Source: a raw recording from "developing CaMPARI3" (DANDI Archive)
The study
CaMPARI is a fluorescent calcium sensor that violet light converts permanently from green to red while calcium is high. It also dims reversibly when it binds calcium, so its sign is opposite to GCaMP. The authors expressed CaMPARI1 and candidate variants in mice with viral vectors and compared them by two-photon imaging of the living visual cortex.

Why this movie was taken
It is one of many recordings made to compare variants. Living mouse phpV15-2 (P60) expresses CaMPARI1 variant 15 after retro-orbital injection of a PHP.N-capsid virus. Imaged at 950 nm, about 120 µm deep, during visual stimulation; type and timing are not stored. Left: fluorescence, darker when calcium rises. Right: same area, the fall below each pixel's 85th percentile in this clip, in noise units (1 black, 12 white), so dimming appears white. Clip 0 to 59.6 s, 150 frames, 0.4 s apart, each averaging 12 raw frames; smoothed in time and space (more on the right). A 172 x 172 px crop of a 512 x 512 field, enlarged 2-fold; crop and excerpt were placed using the authors' traces, not at random. No scale recorded. Motion and bleaching uncorrected; faint flickering mottle is noise, and movement, bleaching, stray light or vessel shadows can also show on the right.

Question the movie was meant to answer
Does the fluorescence of any cell change during the recording, and if so where, when and for how long?

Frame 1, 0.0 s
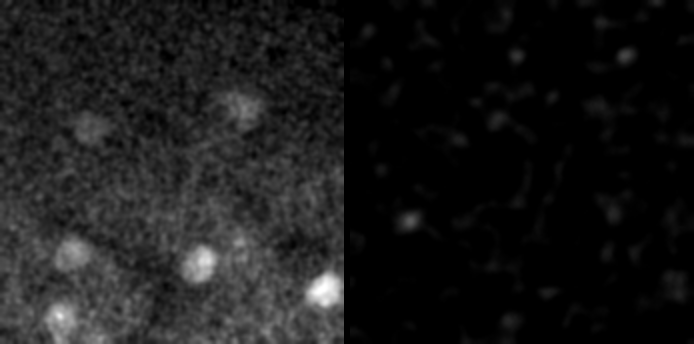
These are probably neurons in superficial visual cortex, likely upper layer 2/3 at this depth, in a living mouse. A blood-borne viral capsid delivered the sensor gene, and the cells' differing brightness probably reflects both how much sensor each one makes and how well its body lies in the focal plane. Six clear cell bodies stand out: two dim ones higher in the field, and four brighter ones lower down, including one cut by the edge. The haze between them is probably neuropil, the mesh of dendrites and axons carrying sensor too fine to resolve, plus out-of-focus light.

When a cortical neuron fires, voltage-gated channels admit calcium, which then is buffered and pumped out over hundreds of milliseconds to seconds. In CaMPARI, calcium-bound calmodulin grips its target peptide and dims the unconverted fluorophore, so an active cell should darken and then recover. The experiment asks whether visually driven or spontaneous activity makes variant 15 do this.

At the start, no cell shows a convincing calcium rise: all six bodies remain fluorescent, and the faint dimming spots look like noise. A weak patch over the edge cell could be the start of a response, but one frame cannot give each cell's resting level.

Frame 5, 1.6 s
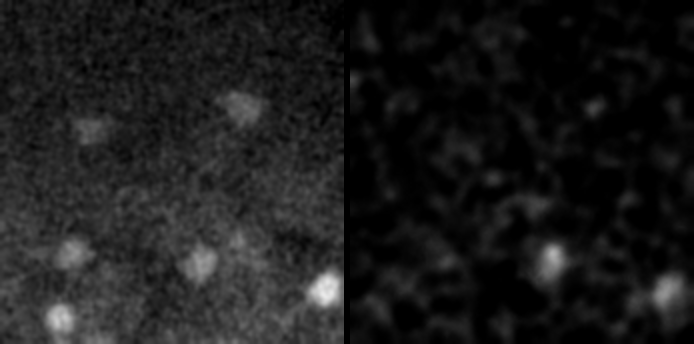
Calcium is probably rising in two neurons: the brighter lower central cell and the one cut by the edge. The edge cell's dimming signal builds from a faint patch at 0.4 s, while the central cell follows with a crescent at 0.8 s that fills most of its body by 1.6 s. By then the central body has lost about 40% of its fluorescence above the haze, the edge body only about 10%. The rise is already slowing in both, so calcium entry by spikes is probably coming closer to balance with removal, though temporal smoothing blurs the true onset.

The bodies hold their positions, so the dimming is not tissue movement, and the two bright cells on the opposite side show no matching rise, which favours cell-specific activity. The haze between the cells also loses about 12% of its fluorescence from 0.4 s. The lower of the two opposite cells does not dim with it, so the light has not simply fallen everywhere; calcium in the many fine axons and dendrites of the neuropil is the likelier cause. Near-simultaneous onsets in bodies and neuropil are compatible with a shared visual drive.

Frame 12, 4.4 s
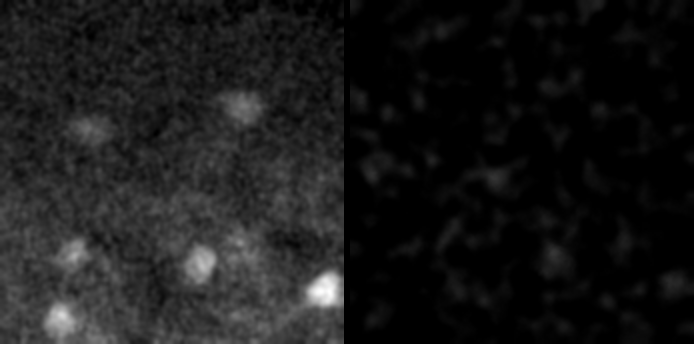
Calcium in both active neurons is probably falling, as sensor molecules release calcium and regain fluorescence. The central cell peaks near 2.0 s, stays high at 2.4 s, then fades to a weak signal now; its body has regained about half of the fluorescence it lost, so it is not yet back at rest. The edge cell holds a weaker, flatter response until about 3.2 s and has now nearly recovered. The clear part of each episode thus lasts roughly 3 to 4 s. Firing probably slowed or stopped, letting pumps and exchangers clear calcium. The sensor may set part of this tail: purified CaMPARI1 releases calcium at about 0.29 per second, a time constant near 3.4 s (PMC6202339), though variant 15 may differ.

Recovery argues against bleaching, which would not reverse. The central signal stays strongest on one side of the body, although the body itself does not move. The haze recovers as well, so neuropil calcium is probably falling in parallel. The two bright cells opposite still show no comparable response, which favours activity in particular neurons.

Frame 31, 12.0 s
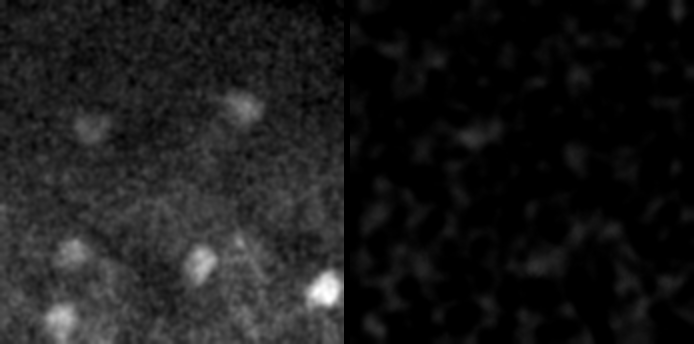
The active neurons finish clearing calcium, and then the neuropil responds a second time. The central cell's dimming signal disappears by about 5.6 s, but its body keeps brightening until 8.4 s, so calcium or its sensor settles more slowly than the dimming signal suggests; that signal shows nothing above a set baseline. The edge cell levels off by about 6 s.

From 8.8 s the haze loses about 15% of its fluorescence within 1.5 s, then partly recovers. This is probably calcium in many axons and dendrites rather than dimmer light or a change of focus, because the edge body loses only about 2% over the same time and no structure moves. It comes about 8 s after the first such dip, which may reflect a repeated stimulus. The third neuron, the upper of the two bright cells opposite, dims somewhat more than the haze around it at 9.2 to 11.2 s, a borderline response.

The central body also darkens steadily from its peak, losing about a quarter of its brightness by 12.0 s while the haze is recovering. Its patch of dimming is still faint, but the opposite trends suggest that calcium is beginning to rise in it again.

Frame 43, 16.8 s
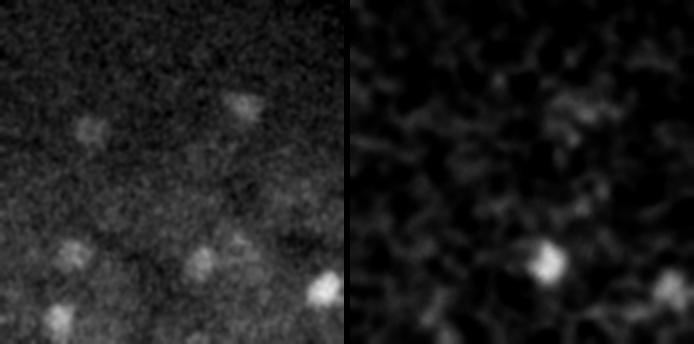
The central neuron probably fires in two further bouts, reloading calcium before it has fully cleared the first. Its dimming signal fills the body by 12.8 s, peaks at 13.2 s, weakens by 14.4 s and is faint at 15.2 s, then returns at 16.0 s and is strongest now, its body clearly darker in raw fluorescence than at 12.0 s. The fast rises and slower first decline fit spike-driven entry followed by pumping and sensor unbinding. In the first bout the edge cell and the nearest upper cell join weakly, the upper cell's spot clearly exceeding the surrounding tissue at 13.2 to 14.0 s. The haze stays bright then, so this bout has little neuropil response with it.

The second bout differs. The haze falls again from about 16.0 s, roughly 8 s after its last fall, and the edge cell now responds plainly alongside the central one. Three falls at this spacing suggest a repeating stimulus: a published CaMPARI protocol showed drifting gratings for 4 s followed by 4 or 8 s of gray (PMC9871923). In mouse visual cortex, neuropil also answers gratings more reliably than single cells do (PMC5519560). The 13 s bout may therefore be spontaneous, or follow the end of a stimulus. The broad patch near the upper cell at 16.8 s spills past its outline, so a second response there remains uncertain.

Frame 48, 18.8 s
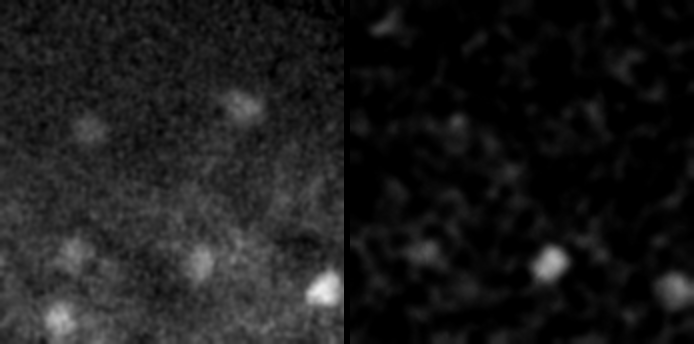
Calcium probably peaks in both active neurons early in this interval and then begins to fall, as entry slows and pumps and exchangers overtake it. The central cell's dimming signal is strongest at 17.2 to 17.6 s, then declines only slightly and still fills its body now. The edge cell rises to its maximum at about the same time and is clearly weaker by 18.8 s. The slow decline could reflect continued low-rate firing or slow sensor unbinding; temporal smoothing also stretches it.

The haze regains much of its fluorescence while both bodies stay dimmed, so neuropil in front of or behind them cannot explain most of this response. The broad patch around the nearest upper cell also fades without resolving into its outline, weakening the case for a response there.

The third neuron is probably weakly active: a faint patch lies over its body from 17.2 s and persists as the mottle clears, and its raw fluorescence stays low while the haze around it recovers. The body has not moved, so movement is an unlikely cause.

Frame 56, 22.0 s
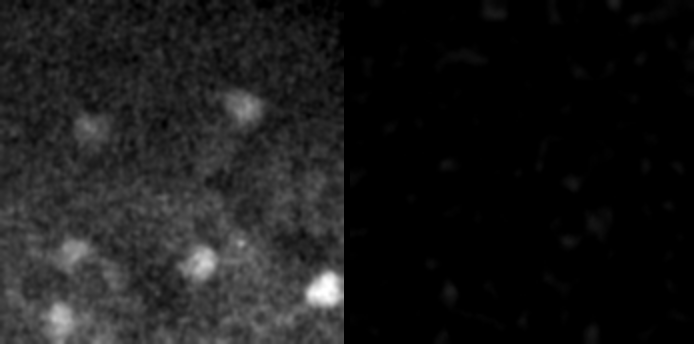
All three responding neurons probably return toward resting calcium together, after a long plateau and a fast end. The central cell's dimming signal stays strong until 20.4 s, weakens at 20.8 s, is a thin remnant at 21.6 s and is gone now; its raw fluorescence has clearly recovered. The edge cell fades over the same period. This bout therefore lasts about 5 s. The plateau suggests firing kept replacing calcium as pumps removed it, and the drop suggests firing then stopped.

The central body regains much of its lost fluorescence in little more than a second. That is faster than purified CaMPARI1 would allow with its 3.4 s unbinding time constant (PMC6202339), so slow unbinding of the sensor alone probably does not make the plateau.

The third neuron now looks more convincing: its patch strengthens over the body at 20.0 to 20.4 s and disappears with the others, while the bright cell below it shows no such signal. A shared end fits loss of a common drive. The haze brightens by about 10% too, so neuropil calcium probably falls with the bodies, but this is much smaller than the central cell's recovery. From 20.0 to 20.8 s, the central signal extends beyond the body, perhaps into a proximal dendrite.

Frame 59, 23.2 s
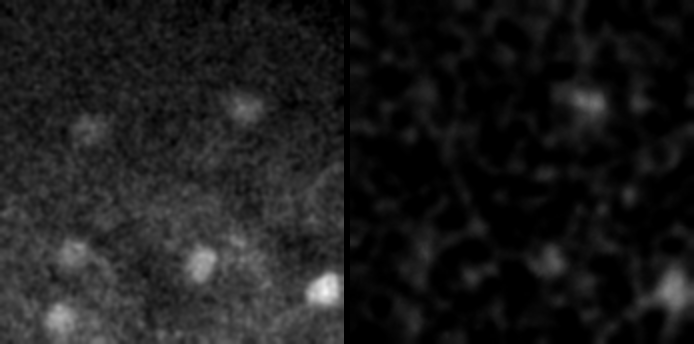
Calcium is probably rising again in the edge cell and, for the first time strongly, in the nearest upper cell. Tissue stays quiet until 22.4 s; a faint patch then forms over the edge cell at 22.8 s and becomes a strong signal by 23.2 s. The upper cell's signal appears almost entirely in that last step, concentrated on its body, which has lost about a third of its fluorescence above the haze since 22.0 s, when it was at its brightest. The central neuron joins only weakly. This order differs from the earlier bouts, in which the central cell dominated, so the neurons may share some input without responding to it identically.

The haze dims as well, only about 6.5 s after its last fall, so this onset comes earlier than the roughly 8 s rhythm of the earlier neuropil dips. It may be spontaneous activity shared across the tissue rather than a response to the next stimulus. The edge and upper cells clearly exceed the mottle, and neither they nor the surrounding tissue move, so movement is an unlikely cause. Persistence followed by recovery in place would strengthen the case for firing.

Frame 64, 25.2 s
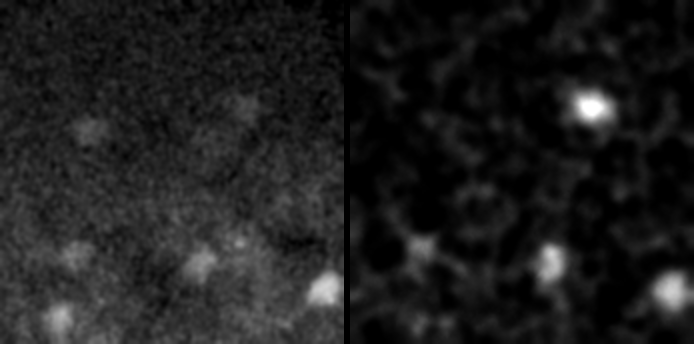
The nearest upper neuron now clearly shows a calcium rise, the strongest dimming seen in any cell so far. Its signal climbs steeply from 23.2 to 24.0 s, tightens onto the body and stays near the top of the display through 25.2 s, while the body has lost about 60% of its fluorescence above the haze since 22.0 s. Sustained firing is probably keeping much of its sensor calcium-bound, though the clipped display could hide a further rise.

The central neuron joins by 23.6 s and the edge neuron stays dimmed, both then roughly level, so entry and removal may be nearly balanced. The third neuron forms a weaker patch over its body by 24.8 to 25.2 s. The haze also dips a second time from about 24.8 s, near the time expected from the earlier 8 s spacing, so the third neuron may be answering a new stimulus that arrives while the upper neuron is already active.

The tissue and cell bodies hold their positions, and the other upper cell stays visible with no matching signal, so persistent dimming in selected bodies favours activity. The upper cell's recovery has yet to be seen.

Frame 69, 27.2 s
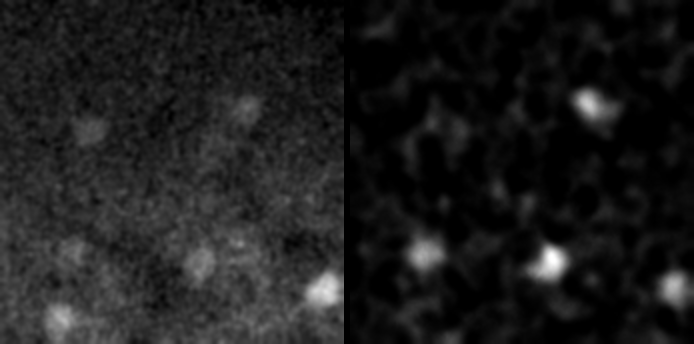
The neurons' calcium now moves in different directions, so they are probably not simply following one shared drive. The nearest upper neuron begins to recover: its dimming signal holds until 25.6 s, then weakens through 27.2 s as its body re-emerges in raw fluorescence. Removal has probably overtaken entry there, and this recovery in place supports real firing in the preceding bout. The edge neuron strengthens to about 26.0 s, then falls. Meanwhile the central neuron climbs further, and the third neuron's patch grows to fill its body, which has lost about 40% of its fluorescence above the haze since 24.4 s, its clearest response yet. Both probably still receive or generate enough spikes to keep calcium entering.

The haze is still dim, but it is already recovering slowly, so neuropil calcium cannot explain these opposite trends. A brief streak leaves the upper cell at 26.0 to 26.4 s along the tapered side of its body, probably a proximal dendrite loaded with calcium. The bright cell below the third neuron is slightly dimmer than before, but without a clear onset, so a response there stays doubtful.

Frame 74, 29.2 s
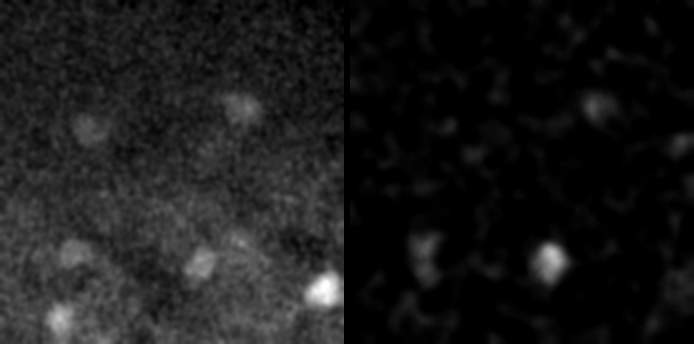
Calcium probably falls in all four responding neurons, but they do not finish together. The edge neuron clears first: its dimming signal is still strong at 28.0 s, then drops sharply and is nearly gone by 29.2 s, ending a bout of about 6 s. The nearest upper neuron declines more gradually to a faint trace, and its body is again plainly fluorescent. This recovery in place supports real, reversible calcium binding rather than bleaching or a lasting focus shift.

The third neuron also brightens in raw fluorescence but keeps an uneven patch, so it has not yet cleared its load. The central neuron lags: its signal rounds to fill the body and dims only slowly, perhaps because low-rate firing still adds calcium, or because it started from a higher load.

The haze brightens too, so neuropil calcium is probably falling at the same time, but this cannot explain the cells' different timing. The bright cell below the third neuron still shows no convincing response.

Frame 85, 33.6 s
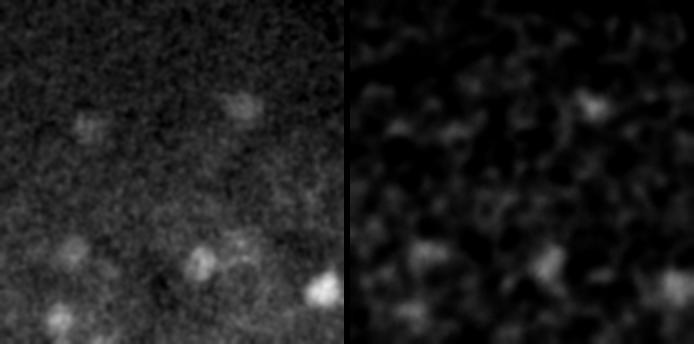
The four responding neurons approach low calcium by 30.4 s, completing the previous bout, though the central one never fully clears. Its lingering dimming signal collapses between 29.2 and 30.4 s and its raw fluorescence recovers, so pumps and exchangers probably caught up once firing stopped. The neuropil haze brightens with it and accounts for a small part of that change.

The central neuron then probably begins another, weaker calcium rise: a faint patch at 31.2 s becomes a clear signal by 32.0 s and fills much of its body at 32.8 s, before the mottle becomes strong. That lead favours renewed firing. It no longer climbs by 33.6 s.

From 32.8 s the haze falls again, close to 8 s after its fall at 24.8 s, and the edge, third and nearest upper neurons dim together with it, so a repeated stimulus may be driving neuropil and bodies. All three bodies exceed cell-free tissue. The cell below the third neuron also carries a faint patch, but its fluorescence has been low since about 23 s, so this is not a clear new response. The tissue has not shifted. Persistence as the mottle recedes would make these rises firmer.

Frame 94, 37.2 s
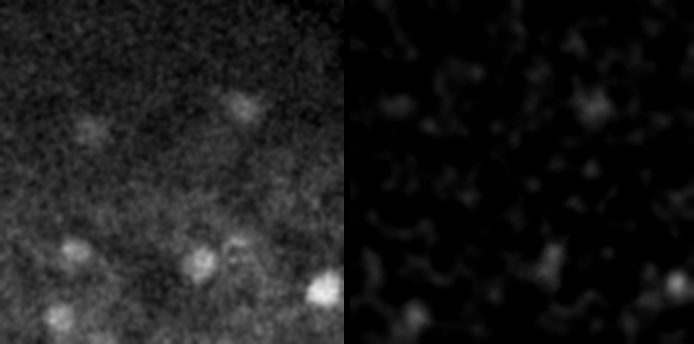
The third, edge and nearest upper neurons do carry raised calcium: their dimming signals outlast the burst of mottle. The third neuron's signal gathers into a rounded patch over its body through 35.2 s, drops sharply by 36.0 s and is gone by 36.8 s, as its raw fluorescence recovers. This bout lasts roughly 2 to 3 s, suggesting that firing stopped and removal overtook entry. The edge and upper neurons stay dimmed until 36.8 s and only now begin to weaken. Neither has fully recovered, so some firing or slow clearance may continue.

The central neuron weakens by 34.4 to 34.8 s but does not clear: it keeps about a quarter of its fluorescence suppressed, with a slight return at 36.4 to 36.8 s. Low-rate firing could hold it there.

The cell below the third neuron has also stayed slightly dimmed since 33.2 s, and its patch is now compact. This is more persistent than noise, but with no sharp onset it could be weak activity or a slow drift in its fluorescence.

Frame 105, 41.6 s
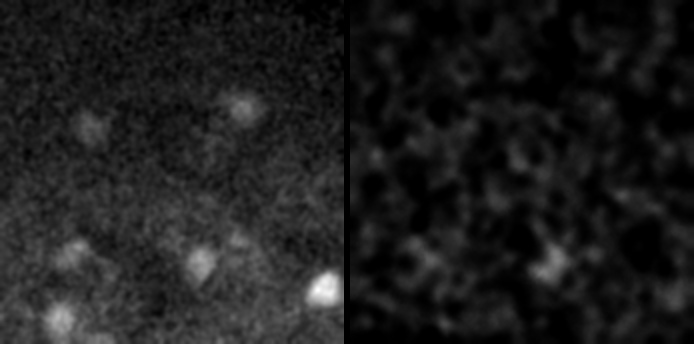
Calcium probably returns to rest in the edge neuron, nearly so in the nearest upper one, while the central neuron stays slightly loaded. The edge cell's dimming signal shrinks through 38.8 s and is gone by 40.0 s, consistent with clearance after its last bout. The upper cell keeps only a thin streak along one side and remains about a fifth dimmer than at its rest level, so a little calcium may linger. The compact patch over the cell below the third neuron fades by 38.4 s, leaving its cause unsettled.

The central neuron's weak signal fills more of its body at 38.8 to 39.2 s, when the surrounding tissue is almost silent, so sparse firing is plausible. It shrinks by 40.0 s, then strengthens through 41.6 s. The haze falls by about 16% from 40.4 s, again close to 8 s after its last fall. The central, edge and third neurons all begin to dim within this step, so visual drive may be reaching neuropil and bodies together, but part of the bodies' early change comes from the neuropil around them.

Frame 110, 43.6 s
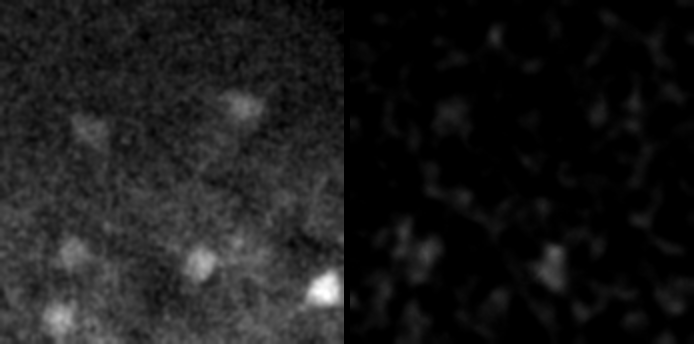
Calcium probably rises and falls together in the central and edge neurons, in another short paired bout. The central cell's dimming signal climbs from 41.6 s to a peak near 42.4 s, holds at 42.8 s, then drops to a weak remnant by 43.6 s as its body brightens in raw fluorescence. The edge cell's patch forms at 42.0 s, peaks at about the same time and is nearly gone now. Both strengthen while the mottle recedes, so spikes likely caused much of the rise, and removal then overtook entry.

Two thin strands diverge from the central body until about 42.4 s; calcium in proximal dendrites could do this, but one brief appearance cannot separate it from noise.

The third neuron is probably active too, more weakly: its body stays about a quarter below its rest level through 43.6 s while the haze around it recovers. It therefore clears later than the other two. No movement of the tissue accompanies this.

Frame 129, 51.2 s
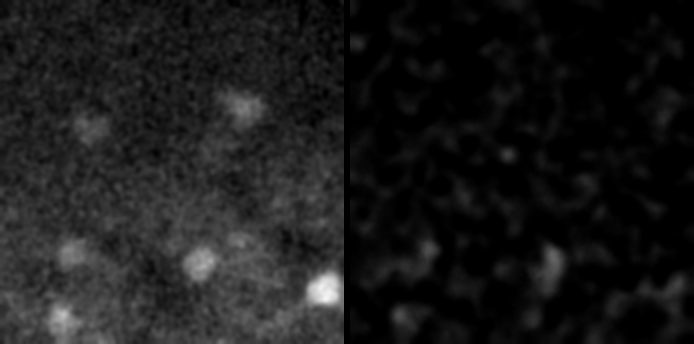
All four responding neurons probably sit near resting calcium from 45.2 to 47.2 s. The remnants over the central and third neurons clear, and the bodies fluoresce steadily. The neuropil haze is bright then too. This full recovery again argues against bleaching as the cause of the earlier dimming.

The haze then falls from about 48.4 s, keeping its 8 s spacing, and the central neuron probably fires another bout. Its body shows no clear dimming signal at 48.8 s, although mottle has already returned. By 50.0 s a compact signal fills the body, which is darker in raw fluorescence, and by 51.2 s only a weaker crescent remains as the body brightens. Removal has probably overtaken entry. The neuropil dims alongside, but the central body exceeds it clearly.

The edge neuron joins weakly: its body loses about 13% of its fluorescence above the haze, less than near 42 s. The third neuron loses about a third, reaching its lowest at 50.8 s as the haze recovers, so it probably responds as well. The nearest upper neuron shows only a brief dip. The weak patch on the cell below the third neuron is not convincing.

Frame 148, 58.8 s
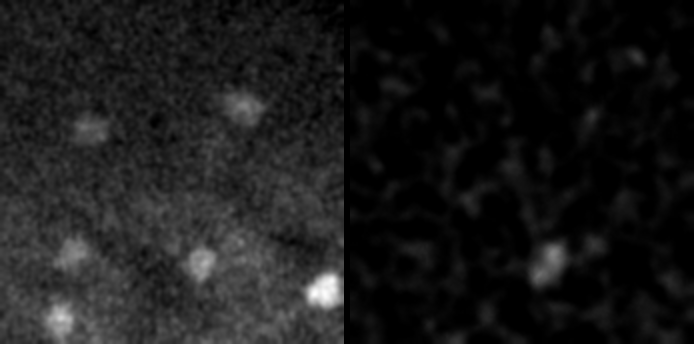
The central neuron finishes clearing calcium from its last bout, rests, and then probably fires again. Its dimming signal still covers much of the body at 52.4 s, although the mottle has receded, so calcium was truly raised there. A trace remains at 53.6 s and none by 55.2 s, making that bout about 4 s long. The body then fluoresces brightly through 57.6 s, suggesting that pumps and exchangers had restored low calcium.

By 58.8 s a new signal fills the body, which is plainly darker in raw fluorescence. The haze begins to dim at about 57 s, again on its 8 s spacing, and the mottle had returned at 57.6 s without marking this cell, so neuropil calcium alone cannot explain the rise. Spike-driven entry within about a second is the likeliest cause, though recovery has yet to be seen.

The third neuron dims modestly with the haze from 57.2 s, by an amount too small to be sure of. The edge neuron has lost only about 5% so far, and the nearest upper neuron shows no convincing response. The central neuron therefore leads this bout, and any shared input reaches its partners weakly or late.

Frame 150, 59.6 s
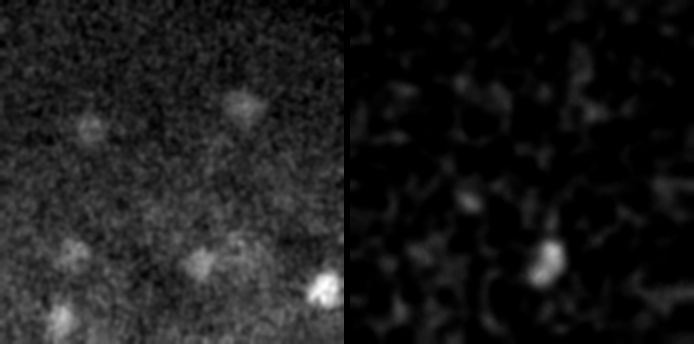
Calcium probably keeps rising in the central neuron until the recording ends, so spike-driven entry still outpaces removal. Its dimming signal strengthens at 59.2 s and again at 59.6 s, staying within the body, which sinks further toward the haze in raw fluorescence. A rise over at least three successive frames strengthens the case for firing, but the peak and recovery fall outside the clip. The signal is two-lobed, though the body itself has not moved.

The edge and third neurons gain only faint patches. The edge body has nevertheless lost about 9% of its fluorescence above the haze since 57.6 s, mostly from 58.4 s, so it is probably joining weakly. A compact spot persists from 59.2 s in tissue with no visible body; it could be an active process or noise.

Over the minute, the central neuron shows the deepest repeated responses, the edge neuron joins with varying strength, the third responds more weakly but in most of the neuropil's 8 s cycles, and the nearest upper neuron is strongly active once. Repeated recovery in place favours reversible calcium binding, in bouts of roughly 2 to 6 s.

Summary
These cells are probably neurons of superficial visual cortex. Spikes admit calcium, which binds variant 15's calmodulin and dims it; pumps and exchangers then clear the calcium and fluorescence recovers. The central neuron acts most often: about 0.8 to 4.4 s, 12.4 to 15.2 s, 16.0 to 21.6 s, 23.2 to 30.0 s, partly loaded from 31.2 to 44 s with peaks near 32.8 and 42.4 s, 49.2 to 53.6 s, and from about 58 s until the clip ends. The edge neuron joins at about 0.4 to 4.4 s, 16.4 to 21.2 s, 22.8 to 29.2 s, 33.2 to 38.8 s and 41.6 to 43.6 s, and weakly near 13, 50 and 59 s. The nearest upper neuron dims weakly near 13.6 s, strongly from 23.2 to about 29.6 s, then moderately from about 33 to 38 s. The third neuron responds from 17.2 to 21.2 s, most clearly from 24.8 to 30 s, then from 32.8 to 36 s, and weakly at 41.2 to 44 s and 50 to 52 s. The haze between the bodies, probably neuropil, dims by roughly 10 to 20% about every 8 s. Bodies repeatedly regain fluorescence in place, so bleaching cannot explain these episodes.

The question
Yes: four of six cells change, mostly for 2 to 6 s. The movie answers this clearly for the central, edge and nearest upper neurons, and for the third neuron at its larger responses. The frame at 16.8 s shows the central and edge pair; 27.2 s shows all four dimmed; 42.4 s shows the central and edge peak; 59.6 s shows the central neuron's final, unfinished bout. The other upper cell shows no convincing response, and the cell below the third neuron only a slow, weak dimming from about 23 to 43 s that could be drift. No measurable tissue shift accompanies the responses. The haze dips are not simply dimmer light, because some bodies stay bright through them. Faint events and exact durations stay uncertain because of noise, smoothing and neuropil around the bodies. Stimulus times are not stored, so visually driven activity can only be inferred from the rhythm.

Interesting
1. The neuropil keeps time. Its dimming starts near 0.4, 8.4, 16, 24.8, 32.8, 40.4, 48.4 and 57 s, with one extra, early dip near 23 s. Three other variant 15 recordings, one from this mouse and two from another, dim with the same 8 s period at a similar phase counted from the start of the recording, which spontaneous activity would not do. A published CaMPARI protocol used 4 s gratings in eight directions followed by 4 or 8 s of gray (PMC9871923), and neuropil in mouse visual cortex responds to gratings more reliably than cells do (PMC5519560). Quite sure of the rhythm, fairly sure that it is visual; test against the stimulus log.

2. Partnerships change. The central and edge neurons dim together strongly near 17, 26 and 42 s, but the edge neuron is weak near 13, 50 and 59 s, and the upper neuron dominates near 24 s. The third neuron dims at least slightly in most of the 8 s cycles. The cells may share visual input but prefer different grating directions; bouts off the rhythm, near 13 and 23 s, may be spontaneous. Moderately sure of the pattern, unsure of the cause; test with repeated trials sorted by direction.

3. Some bouts form plateaus of about 5 to 6 s (16.0 to 21.6 s, 23.2 to 29.2 s). Continued firing could sustain them, or slow unbinding could: purified CaMPARI1 has a time constant near 3.4 s (PMC6202339). The central body recovers faster than that near 22 s, which favours firing followed by a sharp stop, and suggests that variant 15 is not slower in this cell. Fairly sure the plateaus are real; test with simultaneous cell-attached recording.

